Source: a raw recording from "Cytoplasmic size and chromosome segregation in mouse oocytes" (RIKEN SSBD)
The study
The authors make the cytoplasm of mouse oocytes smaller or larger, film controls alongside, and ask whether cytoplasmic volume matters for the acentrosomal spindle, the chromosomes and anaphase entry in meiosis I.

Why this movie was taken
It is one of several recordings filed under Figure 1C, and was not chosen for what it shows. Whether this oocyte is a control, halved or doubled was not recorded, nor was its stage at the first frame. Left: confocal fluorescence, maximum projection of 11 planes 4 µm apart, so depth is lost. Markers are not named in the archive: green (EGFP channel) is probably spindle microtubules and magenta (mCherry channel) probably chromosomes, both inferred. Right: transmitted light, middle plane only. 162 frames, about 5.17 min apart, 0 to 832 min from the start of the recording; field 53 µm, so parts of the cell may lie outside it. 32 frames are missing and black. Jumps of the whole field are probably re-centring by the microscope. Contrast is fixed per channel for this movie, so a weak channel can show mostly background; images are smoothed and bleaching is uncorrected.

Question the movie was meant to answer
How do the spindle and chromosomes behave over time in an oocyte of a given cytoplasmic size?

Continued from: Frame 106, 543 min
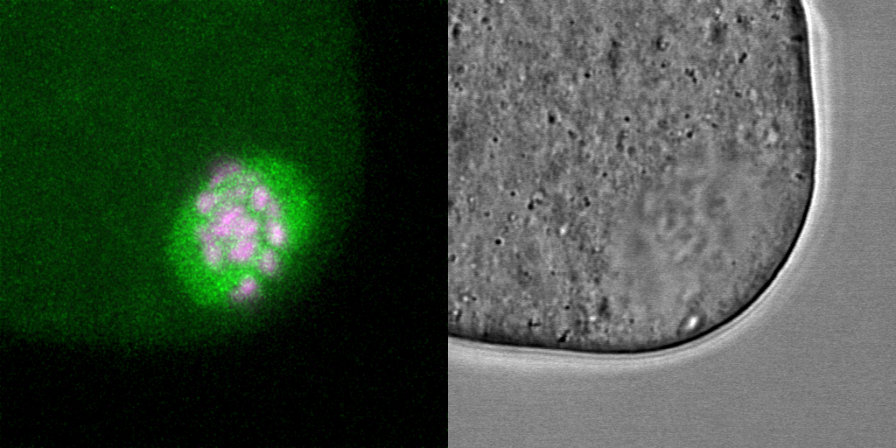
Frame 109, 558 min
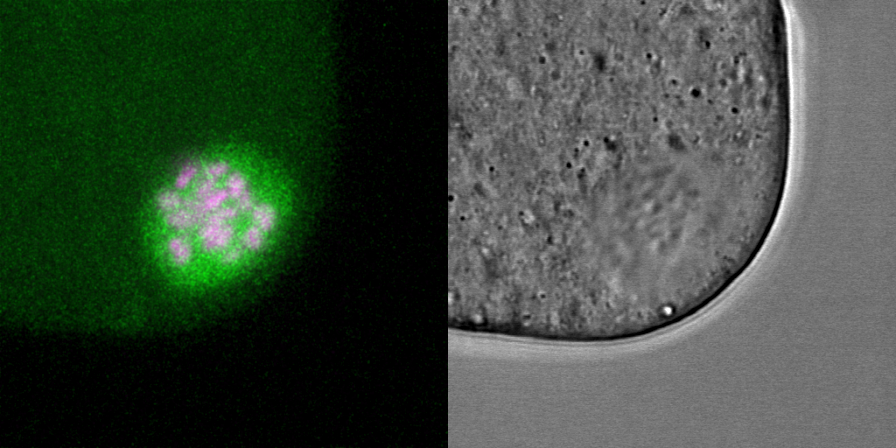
The oocyte remains in late prometaphase or metaphase I, and its most weakly held chromosome has probably just returned to the spindle from another excursion. At 548 min one body at the cortex-facing margin lay at the edge of the microtubule mass, about 5 µm from its nearest neighbours. By 553 min nothing was resolved there, and it has not reappeared at 558 min. It may have regained attachments and rejoined the belt, but it cannot be told apart from bodies already there; spindle rotation could have carried it into overlap with them, or it may have slipped between the widely spaced optical planes.

The other chromosomes have not tightened. Two thick central clusters lying along the spindle axis at 548 min broke into looser groups. One body now stands off toward the interior-facing pole, while the body at the opposite lateral margin persists. The mass has shortened again to about 17-18 µm, so tilt probably contributes, although short axial streaks remain, consistent with stretched bivalents.

About 420 min after nuclear breakdown, homologues have not separated, and within this interval the spindle has shifted only together with the cortex.

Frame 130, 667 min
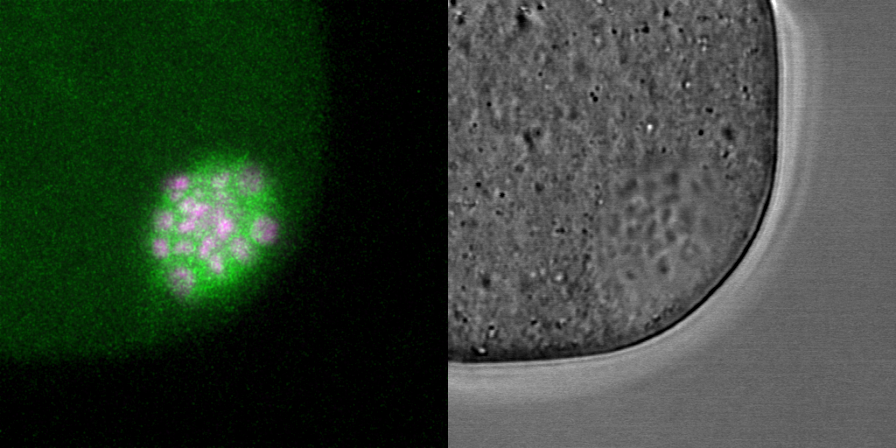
The oocyte is still in prometaphase or metaphase I without anaphase, and its spindle has probably turned so that the chromosome belt is seen nearly end-on. A bar-like body was back at the cortex-facing margin, now within the microtubules, at 564-574 min. At 594 min several bodies were still elongated, with short streaks in transmitted light. By 605-610 min the set had spread into a disc about 15 µm across, with rounder bodies and dot- or ring-like profiles. It was more compact at 630-641 min and had reopened by 657-667 min, when most bodies stand apart within a slightly oval microtubule mass about 17 by 13.5 µm. Bivalents stretched toward the viewer would look like this, and the reversals favour rocking on top of a gradual turn over progressive scattering. Alignment along the spindle axis therefore cannot be judged now.

The outermost bodies still lie at or partly beyond the microtubule margin, so weakly incorporated bivalents remain possible. The centre of the chromosome set is now about 10.5 µm from the nearest cortex. About 530 min (8.8 h) after nuclear breakdown, this oocyte is near the end of the 7-9 h in which controls elsewhere enter anaphase (PMC6168559), so checkpoint delay is only a possibility.

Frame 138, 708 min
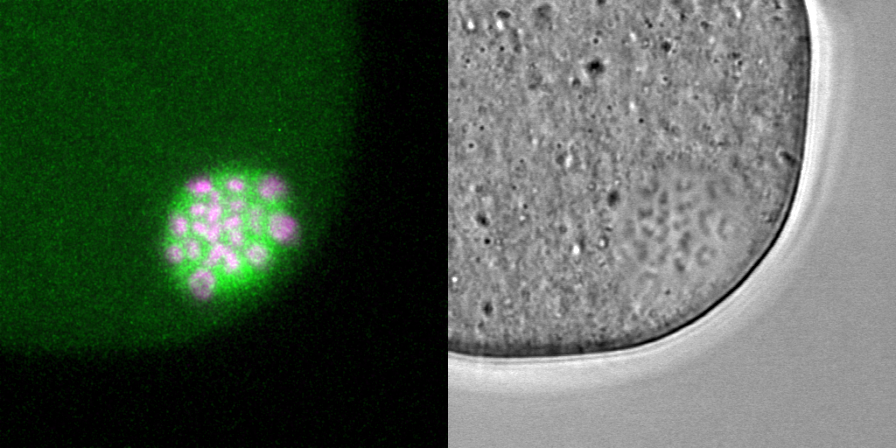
The oocyte is holding in prometaphase or metaphase I, with its chromosome belt still seen nearly end-on. For about 40 min the bodies have kept a similar layout, a disc about 14-15 µm across within a slightly oval microtubule mass. Dark profiles in the single transmitted-light plane coincide with many of the bodies, so much of the set shares one depth, as a plate facing the viewer would. At 708 min roughly 18-20 bodies can be resolved, close to the 20 bivalents expected. That argues against separated homologues, although pairs stacked in depth would be hard to exclude.

Several outer bodies are larger and ring-like, as expected if large bivalents with two chiasmata are viewed along the spindle axis. The body nearest the cortex lay mostly outside the microtubules at 682-687 min, dimmed almost in place at 692 min, and is distinct again by 708 min. It probably slipped between imaging planes.

The spindle's distance from the cortex, just over 10 µm, did not change. About 570 min (9.5 h) after nuclear breakdown, anaphase is late, just past the 7-9 h reported for controls elsewhere (PMC6168559).

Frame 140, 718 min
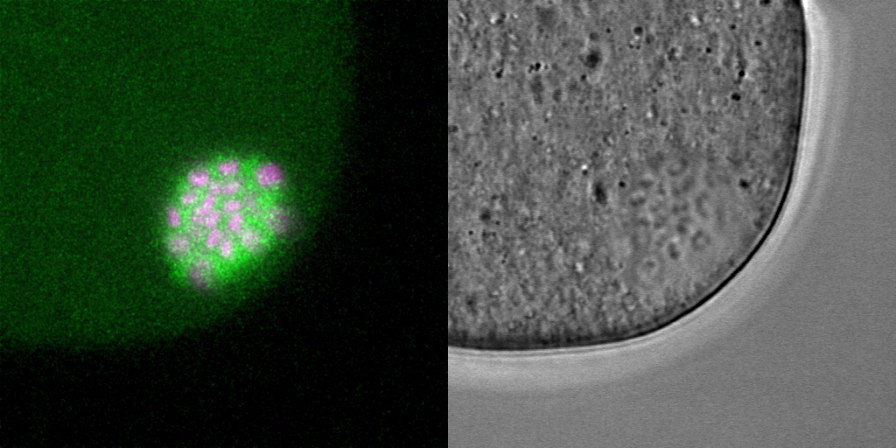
The oocyte is still holding in prometaphase or metaphase I, about 580 min after nuclear breakdown, with no sign that its homologues have parted. Most bodies can be matched across these 10 min. They keep their places in a disc about 14-15 µm across, so the spindle's microtubules are holding the set in a stable lateral layout.

The changes are mainly in the large outer bodies. The one nearest the cortex is bright at 713 min and dims almost in place by 718 min, much as it did at 692 min, while the one at the interior-facing margin also fades. Another outer body brightens again over the same step. Such opposite changes probably reflect slight rocking of the belt, or individual bivalents shifting along the spindle axis, between widely spaced optical planes. A return to the belt or loss from the spindle need not be invoked. The spindle's small displacement partly follows the cortex and is too slight to call migration.

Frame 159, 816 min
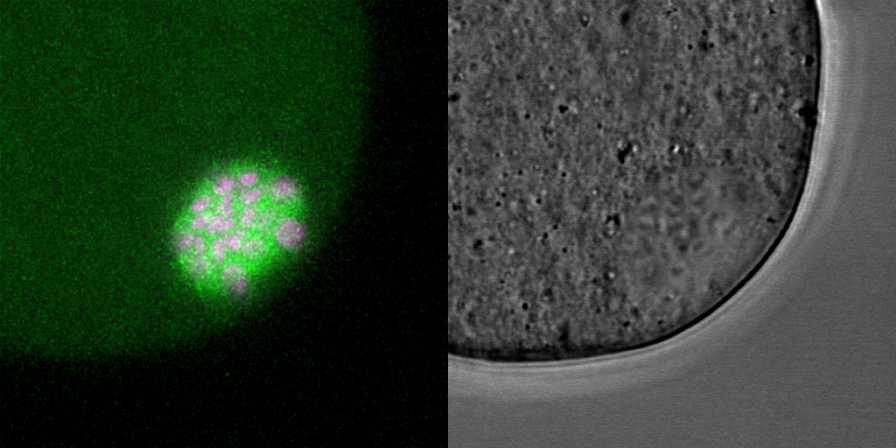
The oocyte is still holding in prometaphase or metaphase I, now about 680 min (11.3 h) after nuclear breakdown and well beyond the 7-9 h in which controls elsewhere enter anaphase (PMC6168559). This looks increasingly like delay or arrest. The chromosomes remain separate bodies in a disc about 14-15 µm across, within an end-on-looking microtubule mass of persistent size. The set shows no doubling in number or reshaping of the spindle to suggest anaphase, although sets stacked in depth remain hard to exclude.

Changes are again local. The large cortex-facing body became bright by 739 min and stays distinct, while two at the interior-facing margin went from compact to broader and fainter between 765 and 816 min. These bivalents are probably tilting or shifting along the spindle axis. The spindle and cortex moved together by about 2 µm and stayed about 10 µm apart, so the earlier approach has stopped.

Persistent checkpoint signalling from weakly attached bivalents could restrain APC/C, but limited competence or light damage could also delay anaphase. The delay alone does not reveal cytoplasmic size.

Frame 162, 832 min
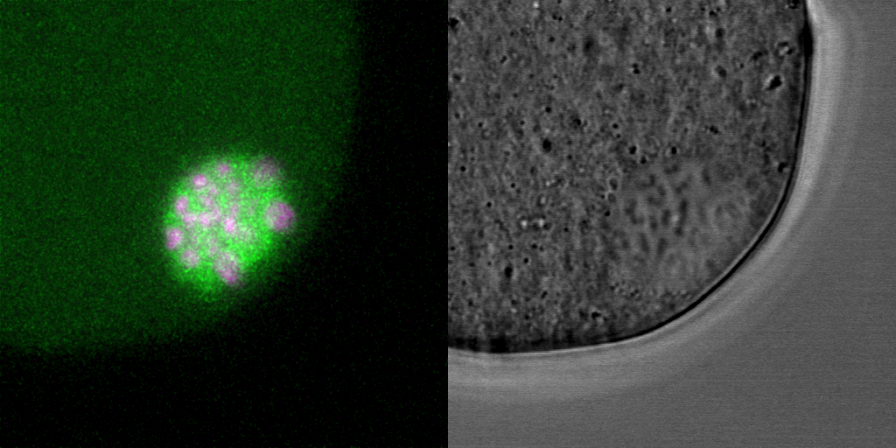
The oocyte ends the recording still in prometaphase or metaphase I, about 695 min (11.6 h) after nuclear breakdown, with no homologue separation or polar body seen. Its chromosomes keep nearly the same layout within the slightly oval, end-on-looking microtubule mass, and the spindle stays about 10 µm from the cortex.

The large bodies at the interior-facing margin, which I read at 816 min as tilting or shifting, were compact again by 822 min. They fade at 827 min and sharpen at 832 min, while a cortex-side body does the opposite. This seesaw suggests slight rocking of the belt through the optical planes rather than lasting bivalent movement.

The spindle therefore formed, became bipolar and came close to the cortex. Viewed from the side, it held a fairly tight chromosome band for about 55 min (445-501 min), with bodies leaving and rejoining at its edge, before turning away from view. Checkpoint restraint of APC/C remains a plausible cause of this delay or arrest, but was not measured. Without knowing cell size with confidence, I cannot attribute it to cytoplasmic volume.

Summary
An oocyte enters meiosis I when CDK1 dismantles the nucleus. Acentrosomal organising centres and chromatin then nucleate a spindle, and kinetochores align bivalents until APC/C permits anaphase. This oocyte kept its nucleus for over 100 min, with a microtubule focus beside it from about 26 min. Its nucleus moved off-centre as chromosomes condensed (119-134 min), and the nuclear outline vanished by 140 min. Microtubules filled the chromosome mass by 150-176 min, displaced chromosomes outward by 191 min and formed a bipolar spindle by 217 min. Meanwhile the chromosome set approached the cortex, from about 24 µm away at 140 min to 16 µm by 207 min, then slowly to 10 µm by about 700 min. Chromosomes gathered into a band by 331-341 min, loosened, and held a tighter band about 5-7 µm wide from 445 to 501 min. Peripheral bodies made excursions, most clearly at 486-491 and 517 min. The spindle then probably turned nearly end-on, with a stable disc of about 18-20 resolvable bodies from 667 min. At 832 min, about 695 min after nuclear breakdown, no anaphase or polar body was seen, suggesting delay or arrest of unknown cause.

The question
Partly. This oocyte assembled a bipolar spindle within about 80 min of nuclear breakdown (140-217 min), brought it near the cortex and held a metaphase-like band for about 55 min (445-501 min). Its chromosomes spread at other times (367-377, 414-434, 506-558 min); tilt contributes, and the end-on view from 667 min prevents judging alignment. No homologue separation was seen by 832 min, although stacked sets cannot be fully excluded. Two other oocytes of this study, about 55-60 µm across, divided about 7.2-7.3 h after breakdown from bands no tighter than this one; a third, near 70 µm, kept an aligned plate for hours and had not divided by about 15.7 h. The link to cytoplasmic size is unanswered. Arcs of cortex before 180 min fit a circle of about 70 µm, closer to an unaltered oocyte than to a halved (56 µm) or doubled (88 µm) one, but much of the outline is out of view and the groups are not recorded.

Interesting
1. Bodies at the cortex-facing margin repeatedly left and rejoined the band (486-496, 517-548 min). Large bivalents there may biorient poorly. Whether this delays anaphase is doubtful: rare misaligned bivalents do not stop division in other work (PMC3898714), though a single bivalent can inhibit cyclin B1 loss (PMC3220673), and another oocyte here failed to divide with an aligned plate. Confidence is moderate for the excursions and low for the cause. Kinetochore tracking in finely spaced planes with fluorescent Mad1 or Mad2 would test this, as would checkpoint inhibition with reversine.

2. The nucleus began leaving the cell centre before breakdown, and the chromosomes had covered about half the distance to the cortex before the spindle was bipolar. Elsewhere migration follows bipolar assembly, 4-7 h after breakdown (PMC6168559). Early off-centring may be a separate process, or the reshaping of this cell may contribute. Confidence is moderate for the movement and low for its cause. Whole-cell 3D imaging with actin or microtubule disruption could separate these.

3. A microtubule focus persisted beside the nucleus for over 100 min before breakdown, while the nuclear outline became rounder. An early active organising centre may not be sufficient to trigger breakdown. Confidence is moderate. Pericentrin labelling, a CDK1 activity sensor and focus ablation would test this.

